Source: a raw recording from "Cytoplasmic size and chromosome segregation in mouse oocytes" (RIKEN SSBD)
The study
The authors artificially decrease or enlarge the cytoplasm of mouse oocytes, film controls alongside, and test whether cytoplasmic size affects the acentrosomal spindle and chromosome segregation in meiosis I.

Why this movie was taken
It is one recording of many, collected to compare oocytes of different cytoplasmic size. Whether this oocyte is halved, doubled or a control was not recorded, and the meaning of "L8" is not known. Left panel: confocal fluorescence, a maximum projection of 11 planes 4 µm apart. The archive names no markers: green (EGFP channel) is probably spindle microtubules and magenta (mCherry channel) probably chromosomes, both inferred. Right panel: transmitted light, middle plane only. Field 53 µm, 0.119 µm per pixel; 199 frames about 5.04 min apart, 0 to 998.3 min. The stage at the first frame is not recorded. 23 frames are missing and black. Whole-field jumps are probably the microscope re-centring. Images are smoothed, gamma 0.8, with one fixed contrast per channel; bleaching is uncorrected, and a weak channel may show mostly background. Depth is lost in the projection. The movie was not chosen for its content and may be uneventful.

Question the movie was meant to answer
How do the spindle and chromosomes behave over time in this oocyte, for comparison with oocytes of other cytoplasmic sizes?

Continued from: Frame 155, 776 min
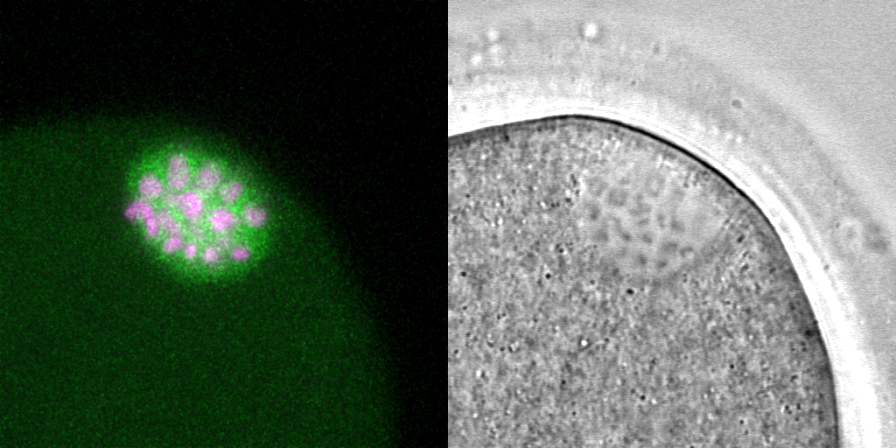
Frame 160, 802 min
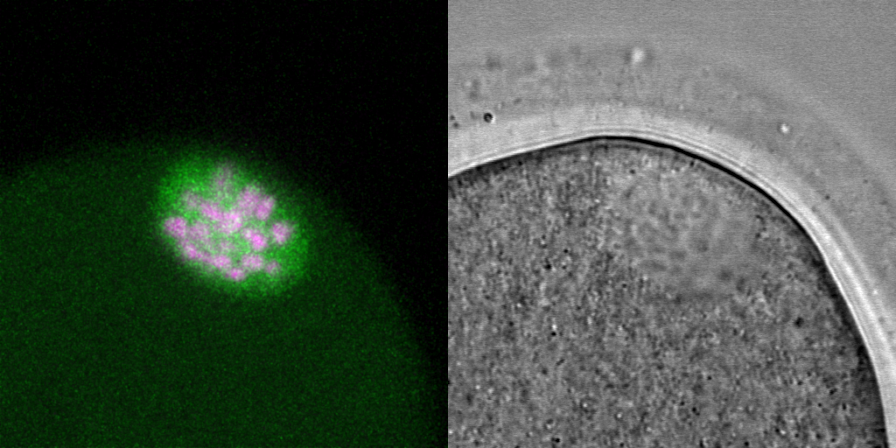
The oocyte is still in late prometaphase or metaphase I, with no sign of anaphase about 12.5 hours after nuclear breakdown. The swing toward an end-on view in my last note does not continue. By 797–802 min microtubules again extend beyond the bivalents at two opposite ends, and the presumed spindle measures roughly 21 by 15 µm. This reversal fits a bipolar spindle that keeps rocking, probably as weak cortical or cytoplasmic forces act on poles that lack centrosomes and astral anchoring. Modest real elongation would look similar.

The bivalents crowd and overlap more in the middle, yet they remain one group with no gap opening along the spindle. The bright body protruding from the interior-side rim until 792 min lies within the microtubules by 797 min, so its exclusion again depends on viewing angle and cannot show poor attachment.

The spindle centre stays about 9 µm from the cortex, within about 1 µm of its earlier position, so it keeps its off-centre place.

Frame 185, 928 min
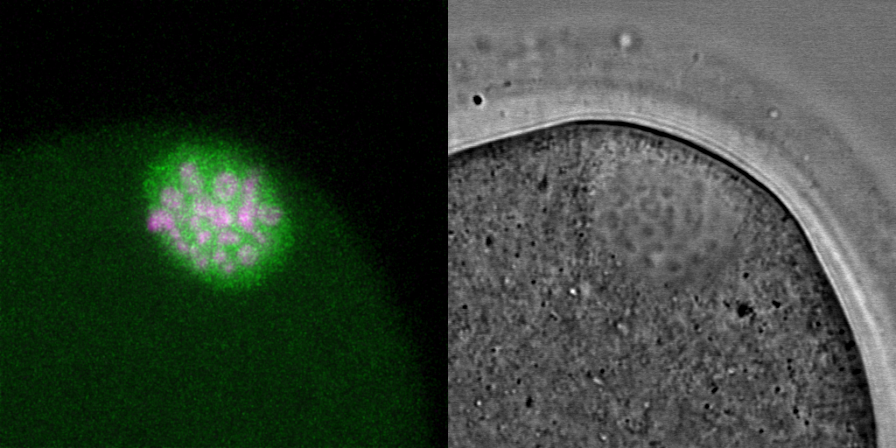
The oocyte remains in late prometaphase or metaphase I about 14.5 hours after nuclear breakdown, with no polar body or visible homologue separation. Such a prolonged delay looks more like an arrest than slow timing. Sustained checkpoint signalling or weak APC/C activation could both explain it; neither is measured here.

The spindle rocks back toward an end-on view. Microtubule zones almost free of bivalents persist at opposite ends at 842 min, then bivalents reach the rim by 867 min and open into a well-spaced field about 15–16 µm across by 928 min. The presumed spindle is then a near-disc of roughly 18 by 16 µm, so the elongation at 802 min was probably mostly tilt.

Several bodies now look ring-shaped with dim centres, compatible with homologues joined by chiasmata on both arms, although marker concentrated at the chromosome surface could look similar. The spindle stays about 9–10 µm from the cortex, holding its off-centre position without moving closer.

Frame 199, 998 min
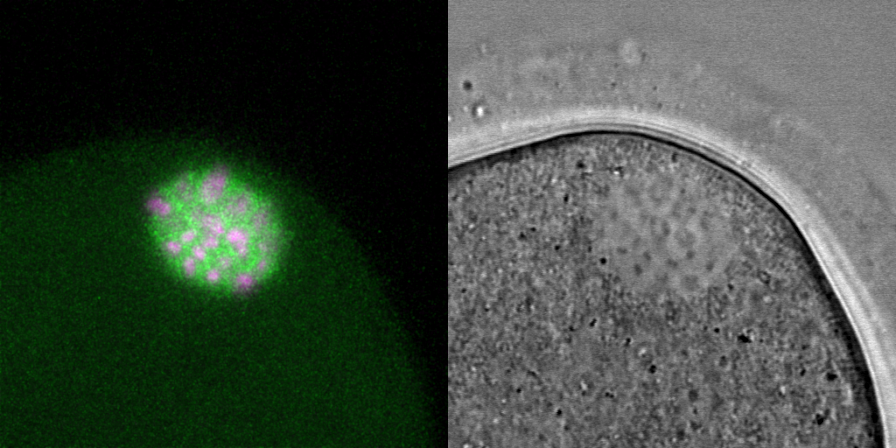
The oocyte ends the recording still in late prometaphase or metaphase I, with no visible homologue separation or polar body in the field nearly 16 hours after nuclear breakdown. The spindle keeps rocking: at 938 min microtubules extend beyond the crowded bivalents at two opposite ends, then from 953 min the bivalents open again into a well-spaced, end-on field about 14–15 µm across. The presumed spindle becomes a disc of roughly 16 µm. Rim bivalents protrude from 973 min after lying within microtubules at 953–963 min, again probably through tilt.

The spindle centre lies about 10 µm from the cortex, perhaps 1 µm farther than before. It therefore stays where its early migration left it, off centre but not pressed against the cortex.

Overall, this oocyte built a lasting bipolar spindle and gathered its bivalents by about 287 min, but showed no anaphase. A separation hidden in depth is unlikely: the oblique views show one group of bivalents, and the presumed microtubule signal never brightens as it does after anaphase in three other oocytes of this study. Persistent checkpoint signalling, weak APC/C activation or experimental stress could hold it; DNA damage, for example, triggers a checkpoint arrest in meiosis I (PMC5665484). Without its size class, the arrest cannot be attributed to cytoplasmic volume.

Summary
A mouse oocyte enters meiosis I when CDK1 dismantles its nucleus. It then builds a spindle without centrosomes, aligns its bivalents and, once the checkpoint is satisfied, uses APC/C to separate homologues. Here the germinal vesicle persisted at 0–35 min and broke down between 35 and 40 min. By 101 min the presumed microtubules formed a bright mass around scattered bivalents, and this mass was already leaving the cell centre. Until about 212 min it kept changing shape while the bivalents shuffled, often at its edge. From 222 min an elongated axis began to hold, and by 287 min the bivalents formed an equatorial band about 10 µm deep. Between 333 and 353 min the spindle probably turned nearly end-on, then rocked between end-on and oblique views. No homologue separation or polar body appeared by 998 min, nearly 16 hours after breakdown, whereas three other oocytes from the study separated homologues about 7 hours after breakdown. This is probably a metaphase I-like arrest; its cause, such as checkpoint signalling, weak APC/C or stress, was not measured.

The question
Partly. The movie shows gradual spindle assembly (66–222 min) at a usual pace, since other mouse oocytes form a stable bipolar spindle 3.4 ± 1.3 hours after breakdown (PMC7253481), then bivalent gathering (242–287 min) and no anaphase. It cannot assess segregation accuracy, because no segregation was seen, and it resolves attachment poorly, because the end-on projection from about 353 min hides events in depth. A hidden anaphase is unlikely, as no polar body or microtubule brightening like that in the dividing oocytes appeared. It cannot attribute anything to cytoplasmic size without the size class. The cortex arcs at 66–368 min fit an oocyte roughly 65–75 µm across, compatible with near-normal size, but partial outlines in one plane cannot exclude manipulation. The oocyte is useful mainly as one measured case of arrest for comparison with classified oocytes.

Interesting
First, the chromosomes moved off-centre early, mostly before the spindle was stably bipolar. They lay about 4–6 µm from the fitted oocyte centre at 66 min, 15 µm at 101 min, 20 µm at 176 min and 21–23 µm from 227 min to 489 min. The fitted radius stayed near 35 µm at most of the early time points, which argues against a focal-plane effect; confidence is moderate to high. Actin-driven displacement could explain it (PMC6959240). Whole-oocyte 3D tracking with and without actin inhibition would test it.

Second, the end-on spindle narrowed from an equivalent diameter of about 17 µm at 360–450 min to 15.5 µm by 450–550 min, then changed little. Because most of this came before the arrest was long, and one dividing oocyte also showed spindle shrinkage before anaphase, prolonged arrest is probably not the cause. Maturation of the metaphase spindle could explain it; confidence is low to moderate, because tilt interferes. Calibrated 3D volumes would test it.

Third, the spindle's turn and later rocking suggest weak anchoring of its poles. Confidence is moderate that it changed orientation, but low that it moved independently of the oocyte. Cortical landmarks tracked alongside both poles would separate these.

